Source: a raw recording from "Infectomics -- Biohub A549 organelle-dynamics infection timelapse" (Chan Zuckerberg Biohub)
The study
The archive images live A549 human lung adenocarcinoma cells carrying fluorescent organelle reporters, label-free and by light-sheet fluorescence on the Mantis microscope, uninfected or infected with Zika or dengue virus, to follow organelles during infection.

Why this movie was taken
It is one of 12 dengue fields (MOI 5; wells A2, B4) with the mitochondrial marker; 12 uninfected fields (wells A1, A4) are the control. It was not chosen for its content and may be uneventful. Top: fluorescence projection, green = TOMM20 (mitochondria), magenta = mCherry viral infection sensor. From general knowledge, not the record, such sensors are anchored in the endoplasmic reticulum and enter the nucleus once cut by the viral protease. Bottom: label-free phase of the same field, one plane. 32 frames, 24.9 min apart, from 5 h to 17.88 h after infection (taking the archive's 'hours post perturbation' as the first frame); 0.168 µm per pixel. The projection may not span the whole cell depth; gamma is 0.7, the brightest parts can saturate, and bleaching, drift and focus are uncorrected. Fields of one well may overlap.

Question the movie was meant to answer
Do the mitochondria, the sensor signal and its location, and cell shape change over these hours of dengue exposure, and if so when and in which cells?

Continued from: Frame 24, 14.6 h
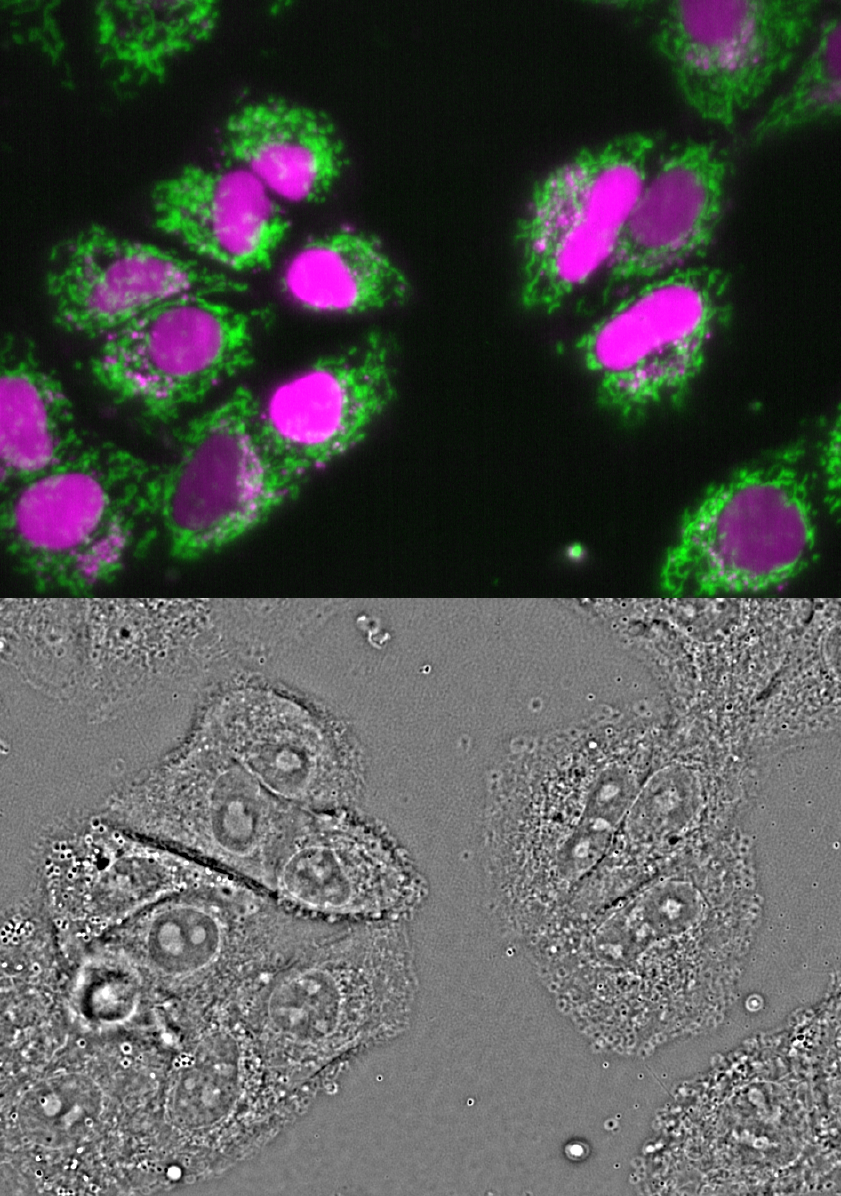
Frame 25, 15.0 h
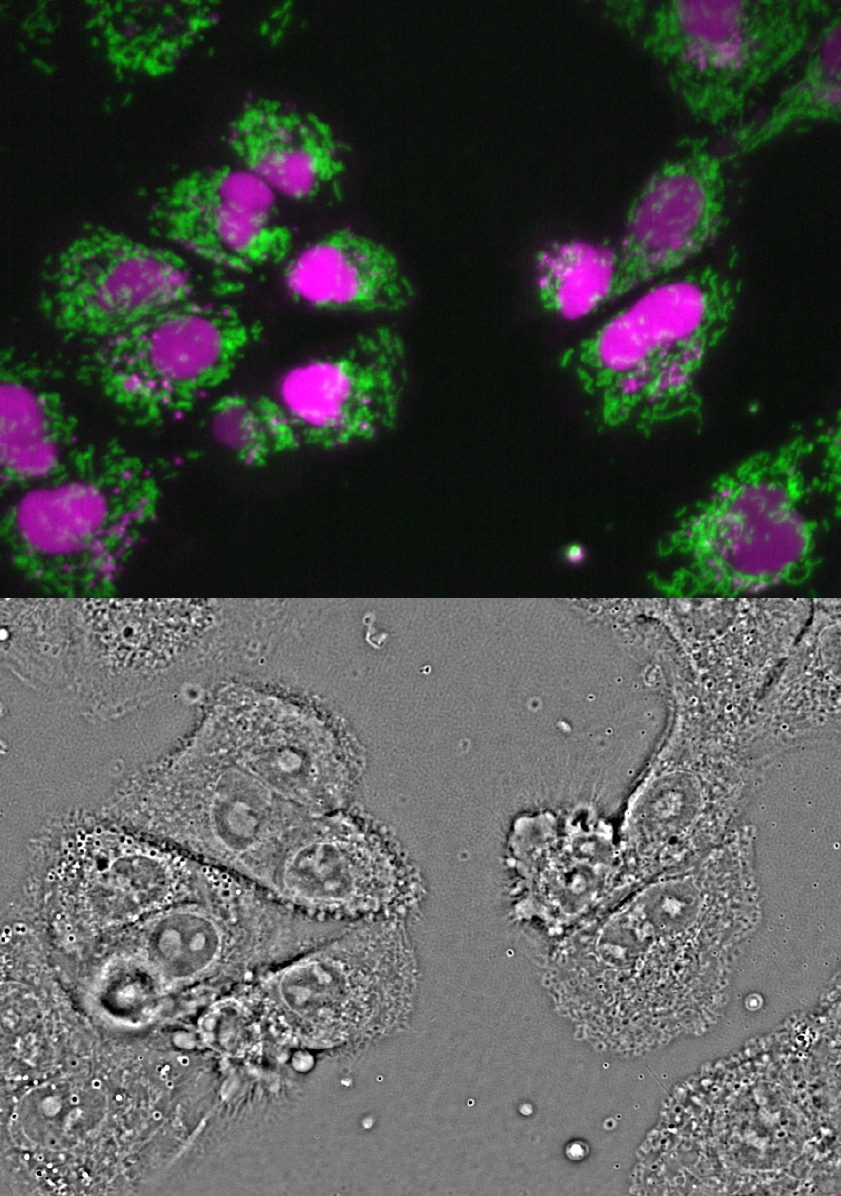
Two cells abruptly contract and bleb within one 25-minute interval, most likely entering apoptosis: the dim cell in the left cluster and one of the two brightest cells on the right. Both shrink to a fraction of their spread area, leaving retraction fibres on the substrate, probably through actomyosin contraction as adhesions let go. The bright cell's elongated double or bilobed nucleus is now compact, with mCherry puncta crowded against it. Both cells still hold nuclear mCherry and some tubular mitochondria, so they look earlier in death than the first cell did at 8.3 h; blebbing mitotic entry is less likely but not excluded.

These cells carry the lowest and among the highest sensor signals, so sensor level does not predict collapse. The dim cell's nuclear signal had shown no sustained rise since 5 h; the bright cell's was too near saturation for much of the movie to follow. Neither showed mitochondrial fragmentation beforehand. Dengue, imaging stress or unrelated death all remain possible. The dim cell adjoined the first dead cell, but its delay of nearly 7 h gives little support for direct spread.

Mitochondria in several survivors look shorter and plumper, and most nuclei look dimmer at the same moment, so a focus or exposure change could explain both.

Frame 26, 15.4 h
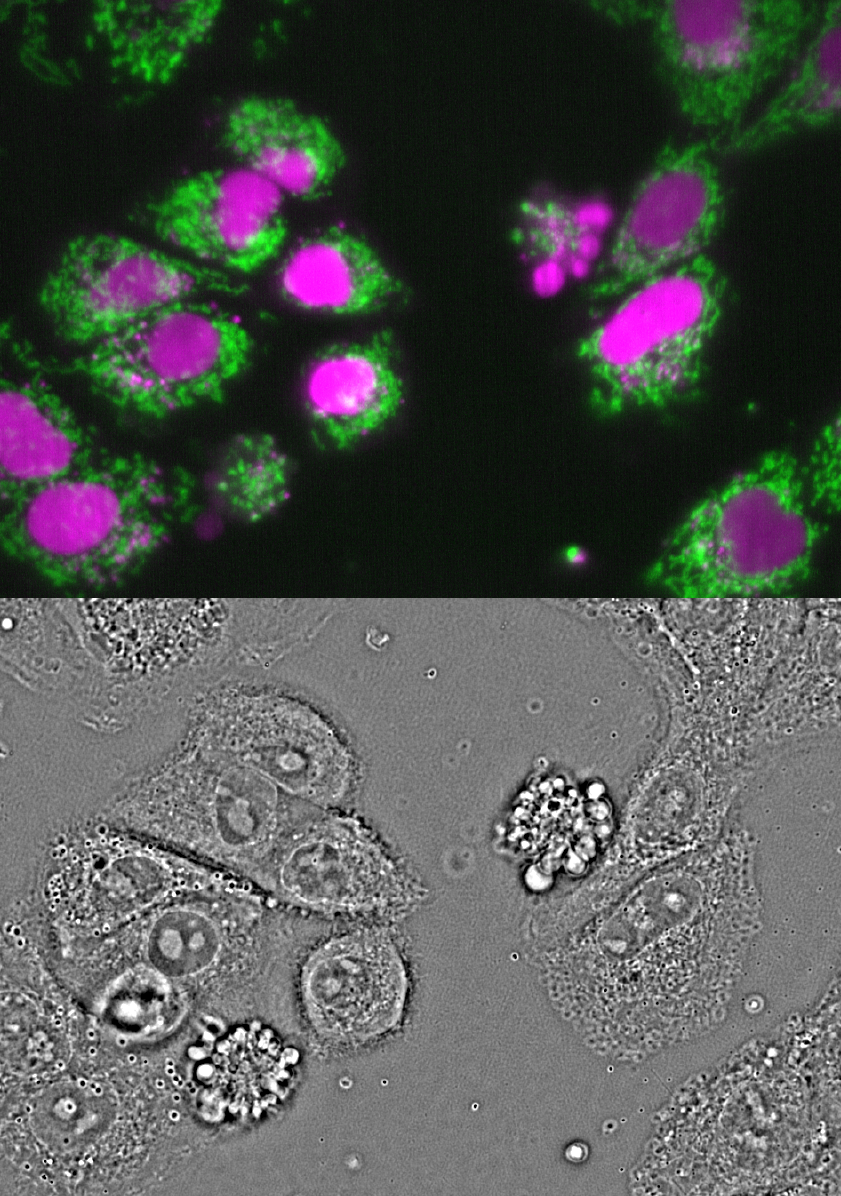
Both contracted cells are now completing apoptosis, which rules out the mitotic entry I had left open. Each has lifted into a compact ball of blebs one frame after contracting, the same pace as the first death. The brightly labelled cell's nuclear mCherry has split into several smooth spheres that coincide with large bodies at its edge. That suggests nuclear fragmentation into apoptotic bodies, although mCherry does not mark DNA and could have leaked into blebs. The dim cell has lost its distinct nucleus, with only a faint mCherry body beside it. In both, TOMM20 has gone from tubules to scattered puncta, so mitochondria broke up during death, not visibly beforehand.

The lower daughter has pulled in its spread margin and rounded up, separating from its dying neighbour. Lost adhesion or neighbour contraction could explain this; it keeps a smooth edge and clear nucleoli, so death is not evident.

Survivors' mitochondria and nuclei look softer and fuller, more likely from defocus than from dengue.

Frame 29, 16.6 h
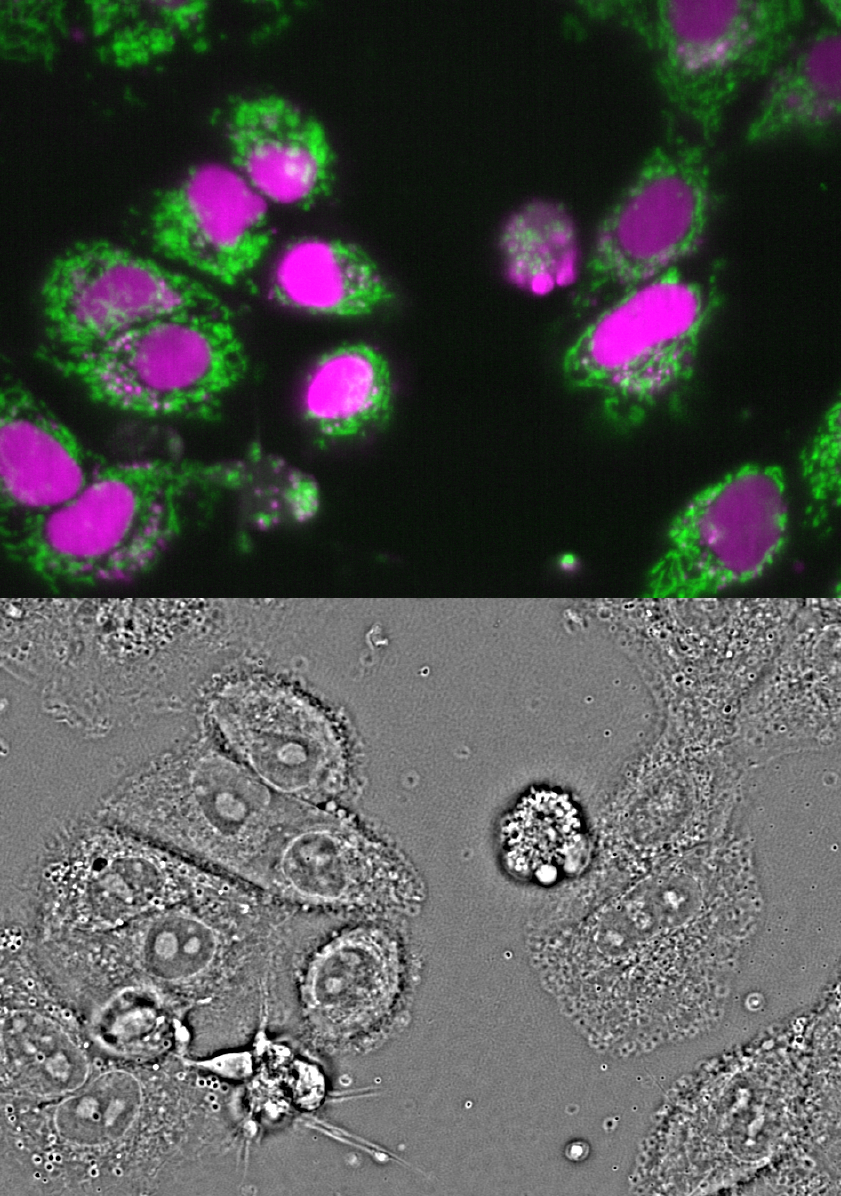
Both dying cells are being dismantled in different ways. In the left cluster, the dim cell keeps its rounded blebs to 15.8 h, then draws them into pointed projections. By 16.6 h it has collapsed into a few dense lumps with long, thin spikes, and TOMM20 remains in puncta and one clump. Retraction fibres or apoptotic membrane protrusions could explain the spikes. The right-hand cell instead contracts into a compact granular ball with dim mCherry spread through it. A few of its mCherry-filled spheres stay at the edge; they look dimmer and smaller at 16.2 h but bright again at 16.6 h, so they probably moved out of focus rather than emptied.

The lower-left survivor appears to send mitochondria toward the dim cell's remains, but engulfment is not shown. The lower daughter stays compact with clear nucleoli, so it survives its neighbour's death.

Surviving mitochondria resolve as threads again at 15.8 h, supporting defocus as the reason they looked softer. The top cell's nucleus brightens from 16.2 h, but only back to its level before the general dips at 15.0 and 15.8 h, so this is recovery from an imaging change rather than a new burst of cleavage.

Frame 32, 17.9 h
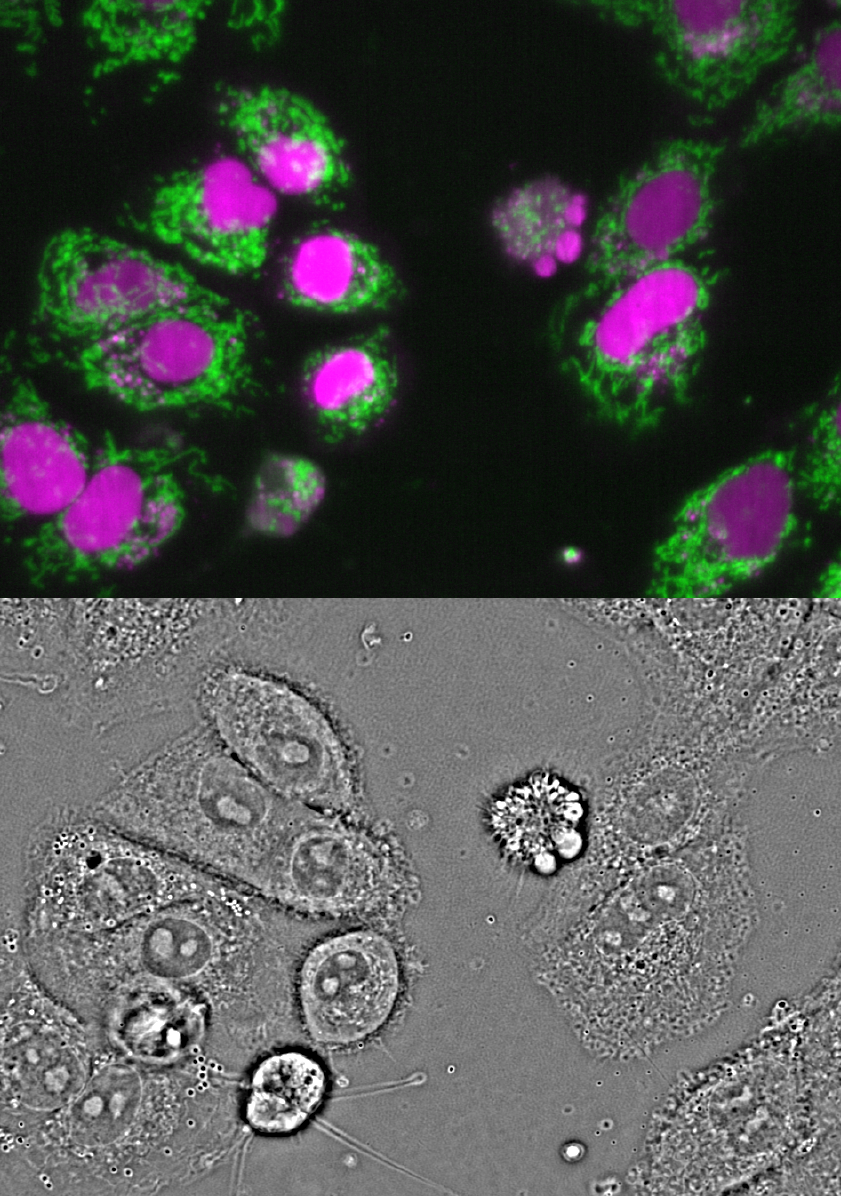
The dim cell in the left cluster has pulled its lumps and projections back into one rounded body by 17.0 h, and it stays so to 17.9 h, so I called it dismantled too early. Residual cytoskeletal tension or swelling could do this. TOMM20 still marks short fragments around unlabelled voids, possibly vacuoles, but no normal network or distinct mCherry nucleus returns, so death still fits better than recovery.

In the right-hand dead cell, a few mCherry-filled spheres still bulge from the granular ball. The first corpse loses its strand to the dim cell and remains among its neighbours. The lower-left survivor's mitochondria withdraw from the dim cell's remains by 17.0 h, which argues against engulfment.

Survivors keep thread-like mitochondria and nucleoli. The top cells' nuclear mCherry dims at 17.0 h, as most other nuclei do, then returns by 17.9 h to nearly three times its 5 h level; most of that rise came before about 11 h. By about 18 h, this field has shown one division, three deaths and a sustained transfer of sensor into several left-cluster nuclei, most clearly the top two, without visible mitochondrial remodelling. Dengue protease is the likeliest cause of that transfer, but it is not proven here.

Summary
Dengue protease would be expected to free the sensor's mCherry to enter the nucleus, while TOMM20 follows the mitochondria. At 5.0 h, A549 cells already carried nuclear mCherry at very different levels, and their mitochondria formed threads and tubules. The two cells at the top of the left cluster then moved their sensor: diffuse cytoplasmic mCherry faded while nuclear mCherry roughly doubled by 8.3–9.6 h, slowed by about 11 h and crept up to nearly three times its starting level by 17.9 h, without division. The lower-left nucleus rose about twofold by 10–11 h. A cell on the inner flank also gained nuclear mCherry by 6.2 h, rounded into mitosis at 7.1 h and became two daughters by 7.5 h, which refilled their nuclei by 8.3 h and later respread, although the lower one rounded up again after 15 h. The left-edge cell blebbed briefly at 7.5–8.3 h and recovered. Three cells died, most likely by apoptosis: one of the dim pair blebbed at 8.3 h, and its neighbour and a very bright cell on the right contracted at 15.0 h. In each, the mitochondrial network visibly broke down only after contraction. The survivors kept nucleoli and thread-like mitochondria.

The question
The movie answers this partly. Sensor signal and location changed: mainly from 5 to about 11 h, most clearly in the top two cells, less in the lower-left, left-edge and middle cells, and little in the bottom-right or dim nuclei. Uninfected cells in well A4 carry the sensor too, yet their nuclei stay mostly no brighter than the surrounding cytoplasm from 5 to 17.9 h, whereas other dengue fields of well B4 have bright nuclei. Sensor cleavage during infection is therefore the likeliest reading. Doubts remain: nuclear signal was present at 5.0 h, while a comparable reporter began moving at about 8 h in U2OS cells [PMC9640912]; the wells may hold different cell lines; and there is no viral staining. Changing cell thickness may add to the rise. Cell shape clearly changed with division and death, but neither can be assigned to dengue. Mitochondria showed no lasting remodelling visible by eye in survivors; shorter, plumper forms around 15 h probably reflected focus.

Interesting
1. Both cells of the dim pair died, nearly 7 h apart, without a sustained sensor rise, while the cells with the clearest rise survived. The dim cells may be sisters sharing susceptibility, or the second may have been affected by the first; confidence is low. Lineage tracking, caspase reporters and viral RNA staining, compared with uninfected wells, would test this.

2. The two brightest cells have elongated nuclei that look bilobed or double, and one died. In another field of the same well the brightest cell also has two nuclei. Polyploidy might raise reporter expression independently of infection; the unusual shape is clear, its meaning uncertain. DNA content, lamin staining and a protease-resistant sensor would separate these explanations.

3. Dead cells were not visibly engulfed, and their remains took different forms: the second dim cell went from blebs to spikes and, by 17.0 h, back to a rounded body, while the bright cell kept mCherry-filled spheres. The shape changes are clear; residual contractility, swelling or secondary necrosis are guesses. Actin, annexin V and membrane-permeability dyes, with ROCK inhibition, could distinguish them.

